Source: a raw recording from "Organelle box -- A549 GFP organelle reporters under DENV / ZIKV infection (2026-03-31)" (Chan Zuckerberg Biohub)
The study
Live A549 human lung adenocarcinoma cells, each well carrying one GFP-tagged organelle marker, were imaged in 3D every 6 hours on a spinning-disk confocal, in two uninfected wells, one dengue-infected well and one Zika-infected well per marker. With this marker there are 9 dengue, 9 Zika and 17 uninfected fields.

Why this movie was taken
It is one field of the dengue well (C6) in this systematic collection, not chosen for what it shows. Left: GFP-tagged RAB11A, a marker for recycling endosomes, as a maximum projection that may not span the whole cell depth. Right: label-free phase of the same field, one plane. There are only 4 frames, at 0, 6, 12 and 18 h after the first; filming began a few hours after virus was added, exact delay and dose not given. Scale 0.352 µm per pixel, so each panel is about 210 µm wide. No channel reports which cells are infected. Fluorescence is shown at fixed contrast with gamma 0.7, and the brightest parts can saturate; bleaching, drift and focus are uncorrected. Cells can move, divide or detach unseen between frames. Fields of one well may overlap and are not independent replicates.

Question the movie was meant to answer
In a well given dengue virus, what happens over 18 h to the RAB11A signal and to the cells' number, shape and appearance in phase, if anything?

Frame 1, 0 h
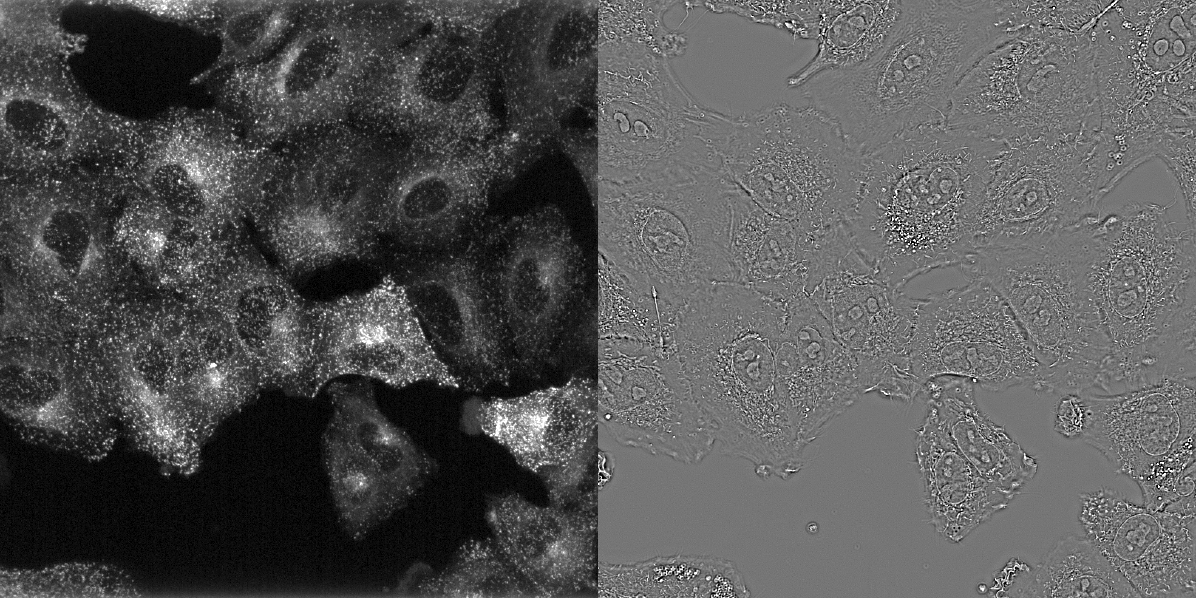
These A549 lung epithelial cells are continually returning internalised membrane and receptors to their surface, and RAB11A marks that route. In other work, this small GTPase, when GTP-bound, recruits effectors such as the FIP proteins and myosin Vb, which carry vesicles from a recycling compartment near the centrosome out to the plasma membrane. Both pools are visible here: fine RAB11A puncta fill the cytoplasm to the cell margins, and most cells also have a denser cluster beside the nucleus. Nuclei appear as darker ovals, and the puncta over them probably lie above or below, brought together by the projection. Marker level differs widely between neighbours, probably reflecting expression and cell thickness.

Dengue virus enters by endocytosis and replicates on remodelled ER membranes. In other work, its particles on their way out co-fractionated with RAB11- and transferrin-receptor-positive membranes (PMC7564011), so infection could alter this compartment or kill the cell.

At this point most cells are flat, well spread and joined in a sheet with open gaps, which leave about a quarter of the field bare; about 20 nuclei with nucleoli can be made out. One cell in the middle of the sheet has coarse, refractile granules around a large, lobed or double nucleus, and a few cells bordering the lower gap carry similar granules, possibly lipid droplets or vacuoles. A few small granular bodies at the gap may be rounded or dying cells. None of this identifies infection, so this is the field's starting state rather than an uninfected baseline.

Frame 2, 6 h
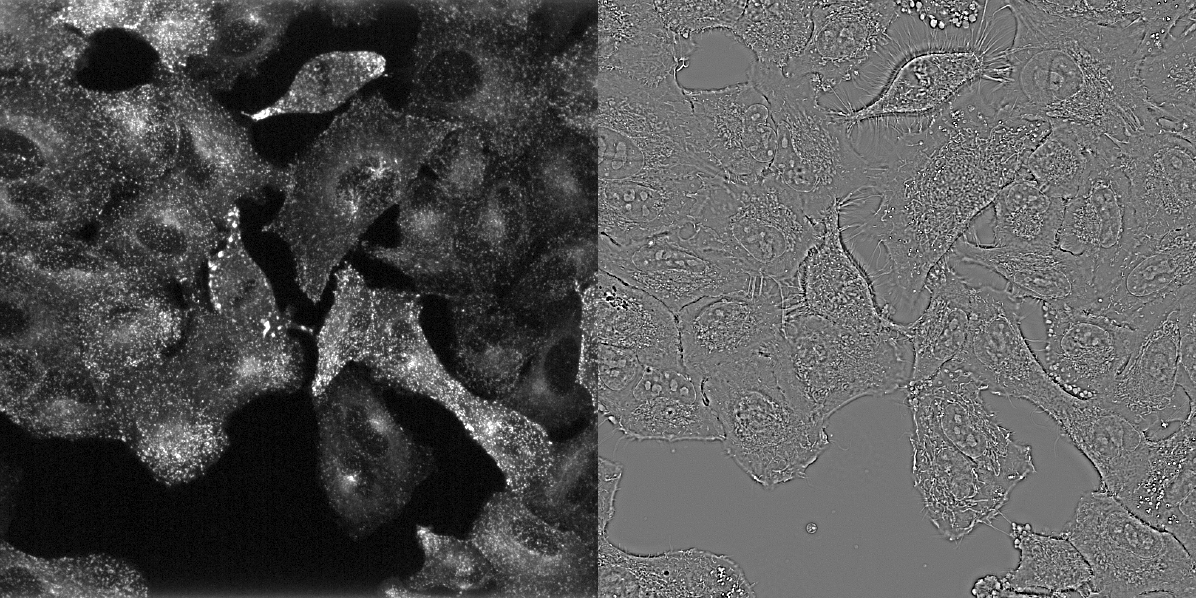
The sheet is dividing and reorganising rather than collapsing. Recognisable nuclei rise from about 20 to about 30. The strongly RAB11A-positive cell at the edge of the lower gap had one nucleus and now two lie side by side, and a cluster of small nuclei stands where one or two were, so several cells have probably divided, though immigration can add to the count. Cells have also pulled apart in the middle, while the small gap near the top narrows and one at the side closes, so bare area barely changes (about 24 to 22% of the field).

Two cells have narrowed, and fine fibres run out from both, probably retraction fibres still stuck where their edges used to lie. One is spindle-shaped with RAB11A enriched at its tips. The other tapers and carries RAB11A-positive bodies about 1.5 to 3 µm across along its margin, perhaps clustered or enlarged endosomes, or membrane folds. Small refractile blebs also bead some gap edges. Migration, division and infection stress could all make cells retract.

A large, flat cell between them has two star-like RAB11A foci about 15 µm apart on either side of its nuclear region, and phase no longer shows a nuclear outline or nucleoli there. Recycling endosomes gather at centrosomes, so this cell is probably in mitosis, with the foci at its spindle poles. Most other cells keep fine puncta and perinuclear clusters, with no field-wide change attributable to dengue.

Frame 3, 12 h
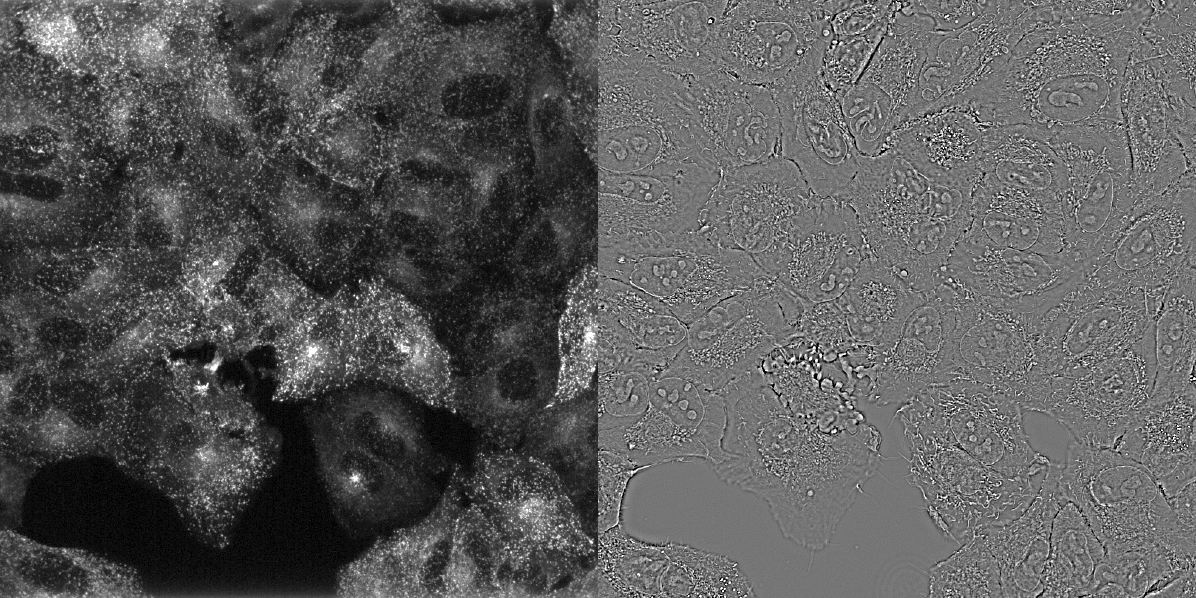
The sheet has largely closed its inner gaps: bare area falls from about 22 to 9% of the field as cells spread and multiply, with about 40 nuclei now recognisable. The spindle-shaped cell with its fringe of fibres is no longer recognisable, so its retraction was probably transient, from migration or division. Border cells also push into the remaining lower gap; one extends a thin lamella with RAB11A puncta reaching toward its tip, where recycled membrane and integrins could support spreading.

Where the two-focus cell lay, one flat cell now holds three clear nuclei grouped around a single RAB11A cluster, with no boundary visible between them. The simplest reading is that the mitosis ended without cleavage and chromosomes re-formed several nuclei, as can happen in tumour cells, although fusion or overlap cannot be excluded.

Beside the lower gap, one elongated cell has pulled away from its neighbours, leaving small holes, and refractile blebs line its edge. It has no clear nuclear outline but keeps RAB11A puncta and a compact star-shaped focus, with bright clumps beside it. This could be a dying cell, but cells blebbing through division look much the same, and in an uninfected field of this set a pair in cytokinesis blebs in this way. It lies over a neighbour's former place; where the tapering cell itself stood, a cell with an intact nucleus now sits.

Elsewhere RAB11A keeps its punctate and perinuclear pools, with no field-wide redistribution.

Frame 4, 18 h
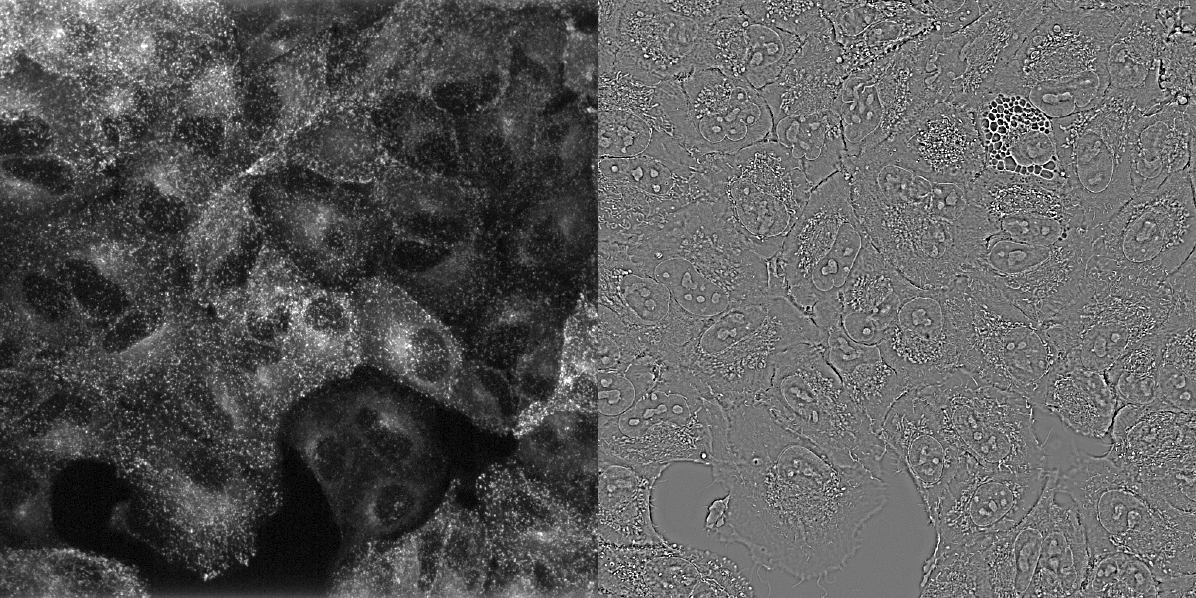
The sheet has absorbed the blebbing site: blebs, holes and RAB11A clumps are gone, and two adjacent cells with intact nuclei about 25 µm apart and fine puncta now lie there. They may be daughters of the blebbing cell that respread after division, or neighbours that spread in if it died and detached. At the lower gap, the border cell has broadened its pointed lamella into a fan, with many puncta toward the free edge, consistent with recycling to an advancing membrane. A small refractile body beside it may be debris or a rounded fragment. Bare area is down to about 5% of the field, and about 45 nuclei are recognisable.

The dim island beside this gap now holds three nuclei instead of two. The lower nucleus and its single bright RAB11A focus have been replaced by two nuclei, one on each side of the old position and each with a weaker focus, so that cell has probably divided.

One cell is newly packed with foam-like vacuoles, mostly 1 to 2.5 µm across, around its nucleus; cells in that place had none at 12 h. RAB11A does not clearly outline them, so swollen endolysosomes or dilated ER are possible. Zika virus induces massive ER-derived vacuoles in other work (PMC6971992), but other stresses also cause vacuolation.

The three-nucleus cell still shares one RAB11A cluster. Average RAB11A signal in covered areas is close to that at 0 h, which argues against strong bleaching, and the sheet remains largely intact. Without an infection readout, dengue's contribution cannot be assigned.

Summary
RAB11A marks endosomes that, in other work, return internalised membrane and receptors to the cell surface. These A549 cells keep two pools throughout: scattered cytoplasmic puncta and denser clusters beside many nuclei. At 0 h they form a flat sheet with gaps. By 6 h several cells have probably divided, central cells have pulled apart, one is spindle-shaped with probable retraction fibres, and another carries large RAB11A-positive bodies at its margin. A third has lost its nuclear outline between two star-like RAB11A foci, probably spindle poles; by 12 h one cell with three nuclei lies there. At 12 h the inner gaps have largely closed, and one retracted, blebbing cell is either dying or dividing. By 18 h intact cells cover that site, a cell in the dim island has probably divided, a border cell has fanned into the lower gap, and one cell is filled with large vacuoles. Recognisable nuclei roughly double, from about 20 to about 45, so division, immigration or both outweighed losses. Six-hour intervals hide how individual cells moved or divided.

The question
This movie answers partly. It describes the cells well but cannot attribute anything to dengue. RAB11A stays punctate and perinuclear from 0 to 18 h; its mean level in covered areas stays within about 7% of the start and punctum density is steady, so neither redistribution nor strong bleaching shows. Cells do not thin out: bare area falls from about 24 to 5% of the field. Three uninfected fields filmed the same way also fill in (33 to 5%, 54 to 23% and 37 to 9%), with similar puncta, retraction fibres and blebbing dividing cells, so sheet closure and these local shape changes need no viral cause. There is no infection readout or pre-infection baseline here, so widespread infection with little effect and low infection both fit.

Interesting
1. One cell acquires foam-like perinuclear vacuoles, mostly 1 to 2.5 µm wide, between 12 and 18 h without clear RAB11A outlines. They could be swollen endolysosomes, macropinosomes or dilated ER; Zika virus induces ER-derived vacuoles in other work (PMC6971992). The vacuolation is clear, its origin and viral link unknown. Test with LAMP1 and ER markers, dextran uptake and dengue NS3 or dsRNA staining, counting uninfected wells too.

2. A flat cell with two RAB11A foci 15 µm apart and no nuclear outline at 6 h is followed by a cell with three nuclei around one RAB11A cluster at 12 and 18 h. A granular cell with a lobed or double nucleus lay there at 0 h, so an already abnormal cell may have entered mitosis and failed to cleave. I am fairly sure of the three nuclei, less sure of the lineage. Test with DNA, tubulin and centrosome labels every few minutes, in infected and uninfected wells.

3. A blebbing cell at 12 h keeps RAB11A puncta and a star-shaped focus, and two intact nuclei lie there at 18 h. Division fits at least as well as death. Its link to the cell with large RAB11A bodies at 6 h is weak, because it sits over a neighbour's place some 30 to 40 µm away. Test with frequent imaging, a caspase reporter and a membrane dye.

